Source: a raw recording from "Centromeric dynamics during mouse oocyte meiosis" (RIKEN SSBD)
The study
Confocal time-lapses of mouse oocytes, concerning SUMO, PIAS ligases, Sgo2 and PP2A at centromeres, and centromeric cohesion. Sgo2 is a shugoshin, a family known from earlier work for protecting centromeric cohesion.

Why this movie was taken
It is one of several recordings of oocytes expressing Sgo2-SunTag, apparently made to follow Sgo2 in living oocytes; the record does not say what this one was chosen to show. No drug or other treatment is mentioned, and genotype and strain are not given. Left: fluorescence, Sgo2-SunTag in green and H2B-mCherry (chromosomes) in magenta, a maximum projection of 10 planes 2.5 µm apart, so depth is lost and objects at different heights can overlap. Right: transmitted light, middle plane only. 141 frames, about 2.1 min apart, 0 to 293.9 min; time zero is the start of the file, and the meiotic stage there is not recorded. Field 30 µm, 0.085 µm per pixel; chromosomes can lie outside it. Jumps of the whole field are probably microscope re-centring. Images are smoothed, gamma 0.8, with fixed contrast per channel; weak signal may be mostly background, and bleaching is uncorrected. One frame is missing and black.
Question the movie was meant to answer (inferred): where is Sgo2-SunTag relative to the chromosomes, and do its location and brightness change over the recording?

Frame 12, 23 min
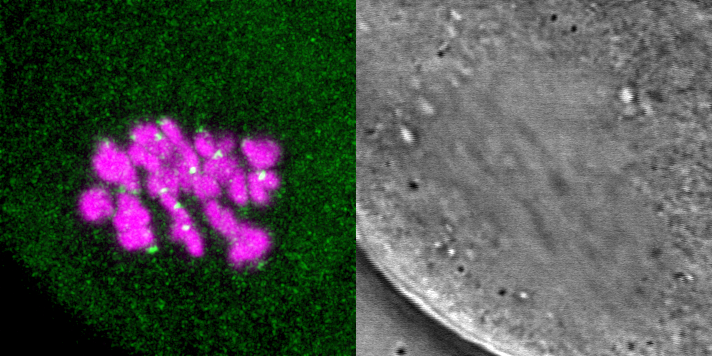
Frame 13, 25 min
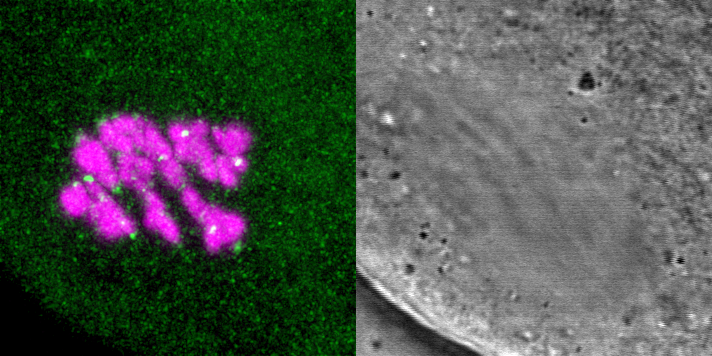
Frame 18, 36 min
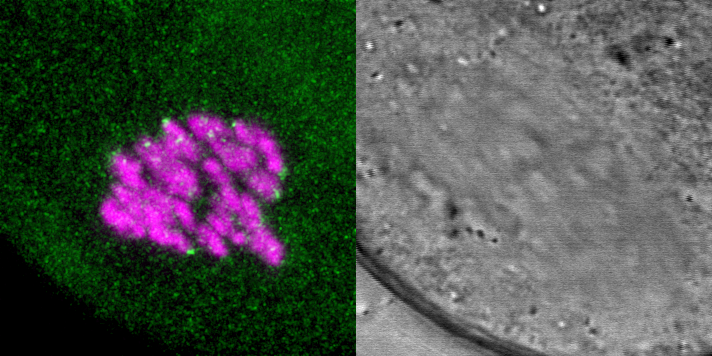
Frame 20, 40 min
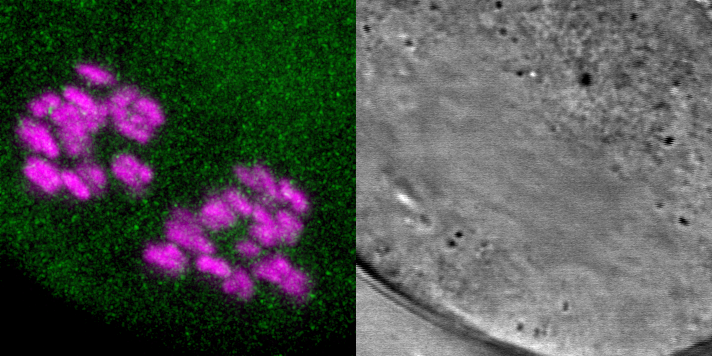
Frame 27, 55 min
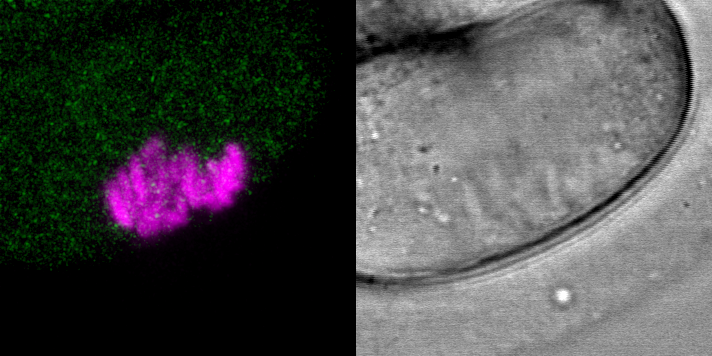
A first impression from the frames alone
Centromeric Sgo2 foci collapse within a few minutes of homologue separation, on both sets at once. Seen: foci are still clear on the pole-facing edges at 36 min, when the group has already broken into more numerous lobes. They drop at 38 min and are almost gone from both sets at 40-42 min, while H2B stays bright. Established: Sgo2 is thought to protect centromeric Rec8 while separase is active. Inference: protection may only need to outlast a brief separase pulse, or a smaller undetected pool or already bound PP2A may suffice. The loss could be anaphase-triggered degradation, or release once kinase activity or tension falls. The order is resolved only to one or two 2.1 min frames, and fast movement or SunTag detection limits could exaggerate the loss.

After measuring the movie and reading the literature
Cohesion guardian Sgo2 vanishes as homologous chromosomes part
In 4 of 4 filmed mouse egg cells, the bright dots of the cohesion-protecting protein Sgo2 fade to about a fifth or less of their earlier brightness within about 4 minutes of the paired chromosomes starting to separate, and to background by 6-11 minutes; papers already report this loss and link it to destruction of the protein.

First, what these files cannot test: why Sgo2 leaves, and what its loss means for cohesion. There is no drug, mutant, separase, Rec8 or PP2A signal, no z-stack and no centromere marker. The probable source paper could not be read.

What is seen: Sgo2, which shields centromeric cohesion from separase in meiosis I, disappears from view as homologues part, in 4 of 4 oocytes. In the main oocyte 15-25 foci stand above cytoplasm in every frame before splitting; then 14, 11, 6 and 0 in four successive frames. Brightness above a same-frame cytoplasm control falls from 0.66 of metaphase at splitting to 0.15 about four minutes later. In the other three it is 0.20, 0.19 and 0.09 at that time. All reach background between 6 and 11 minutes, though L24 briefly rises to 0.30 and the main movie keeps a residue near 0.1 in some later frames. While both sets are in view, both dim within a frame or two (5/6, then 2/4 foci in the main movie). Foci are detected later by the same method, clearly in three of four movies.

Could processing have made this? Mostly no. A maximum projection does not sum overlapping spots, chromatin contrast rises rather than blurs, and cytoplasmic green is flat during the fall. It drops only afterwards, as the field moves. Mean H2B does fall 20-30%, but summed H2B does not during the main fall. Sparse planes add noise and can hide weak foci, so 'undetected' is safer than 'gone'.

Why? The literature offers the mechanism. A live SGO2 reporter in mouse oocytes is destroyed late in meiosis I through APC/C motifs (PMC12017502), the nearest paper opened. Another states that most endogenous Sgo2 is displaced at meiosis I exit and returns for metaphase II, and that cohesin may then rely on undetectable Sgo2 or on SUMO, citing Ding et al. 2018 (PMC12436617). That overlaps one of the reader's ideas; a brief separase pulse and already bound PP2A remain untested. Flat cytoplasm does not decide between destruction and release, since unbound SunTag antibody probably dominates it (inference). In male meiosis the loss is placed later (PMC2652116).

Dimming before visible separation is clear in only 1 of 4 oocytes (L10), hinted in one, not seen in two, so it is not claimed.

Verdict: real and repeated in 4 of 4 oocytes of one experiment, already known, with a published mechanism. What is left is fine timing of foci on both sets, which the unread source, probably Ding et al. 2018 (identified partly from memory), may already show.

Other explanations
1) Release without destruction: fits speed and flat cytoplasm; not excluded; about 35% as the main step. 2) Loss of tension as the sole trigger: fits timing; the dimming before splitting in 1 of 4 oocytes (L10) argues weakly against; about 5%. 3) Imaging artefact as the main cause (blur, sparse z planes, projection, bleaching): chromatin contrast rose at the loss (main 0.12 to 0.147; also L18 and L24; L10 not measured for this), a maximum projection does not add overlapping foci so less overlap should not dim peaks, and foci are detected again later; about 3-5%. Planes 2.5 um apart do make single frames noisy and could skip foci. 4) SunTag-Sgo2 differing in timing from endogenous Sgo2: cannot be tested here; affects timing more than the existence of the loss, given a check. In spermatocytes loss is placed later, at telophase I/interkinesis. 5) Detection limit: a residue of about a tenth of metaphase (main, L18) or a few per cent (L10) could remain; single foci below about a third of mean brightness are lost in noise. This limits 'gone', not the fall.

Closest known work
Nearest: PMC12017502 (opened): live SGO2 reporter in mouse oocytes destroyed late in meiosis I, about 30 min before polar body extrusion, with APC/C motifs tested. Same: live, exogenous SGO2, same stage, fast loss. Differs: reporter protein level, not foci on each homologue set, in the passages read. PMC12436617 (opened): most endogenous Sgo2 displaced at meiosis I exit (citing Gryaznova 2021, Mengoli 2021), back by metaphase II; names undetectable Sgo2 and SUMO as explanations. PMC2652116 (opened in passages): SGOL2 lost at telophase I/interkinesis and reloaded in mouse spermatocytes; male, fixed, later. PMC8629431 (passages): centromeric cohesin protected by SGOL2 until late telophase I; function, not foci timing. PMC8013787 (passages): Sgol2 persists at anaphase II onset, a contrast. PMC5457479 (passages): removal from arms, a different event. PMC5612927, PMC7617652, PMC7072534 (passages): no matching loss found. PMC1796771 unavailable. Left as new: only frame-by-frame foci timing on both sets in four oocytes, possibly in the unread source.

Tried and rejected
First threshold (20) gave counts close to the cytoplasmic expectation in three movies and was dropped. Sigmoid midpoints (0.4-4.0 min, widths 9-14 min) rest on noisy baselines and are not used. Saturation: some metaphase foci saturate (median 6-112 pixels per frame), so the fractional loss is if anything underestimated. Dimming before splitting as a general feature: rejected, 1 of 4. Tracking individual centromeres was not done: projection with 2.5 um planes and no centromere marker.

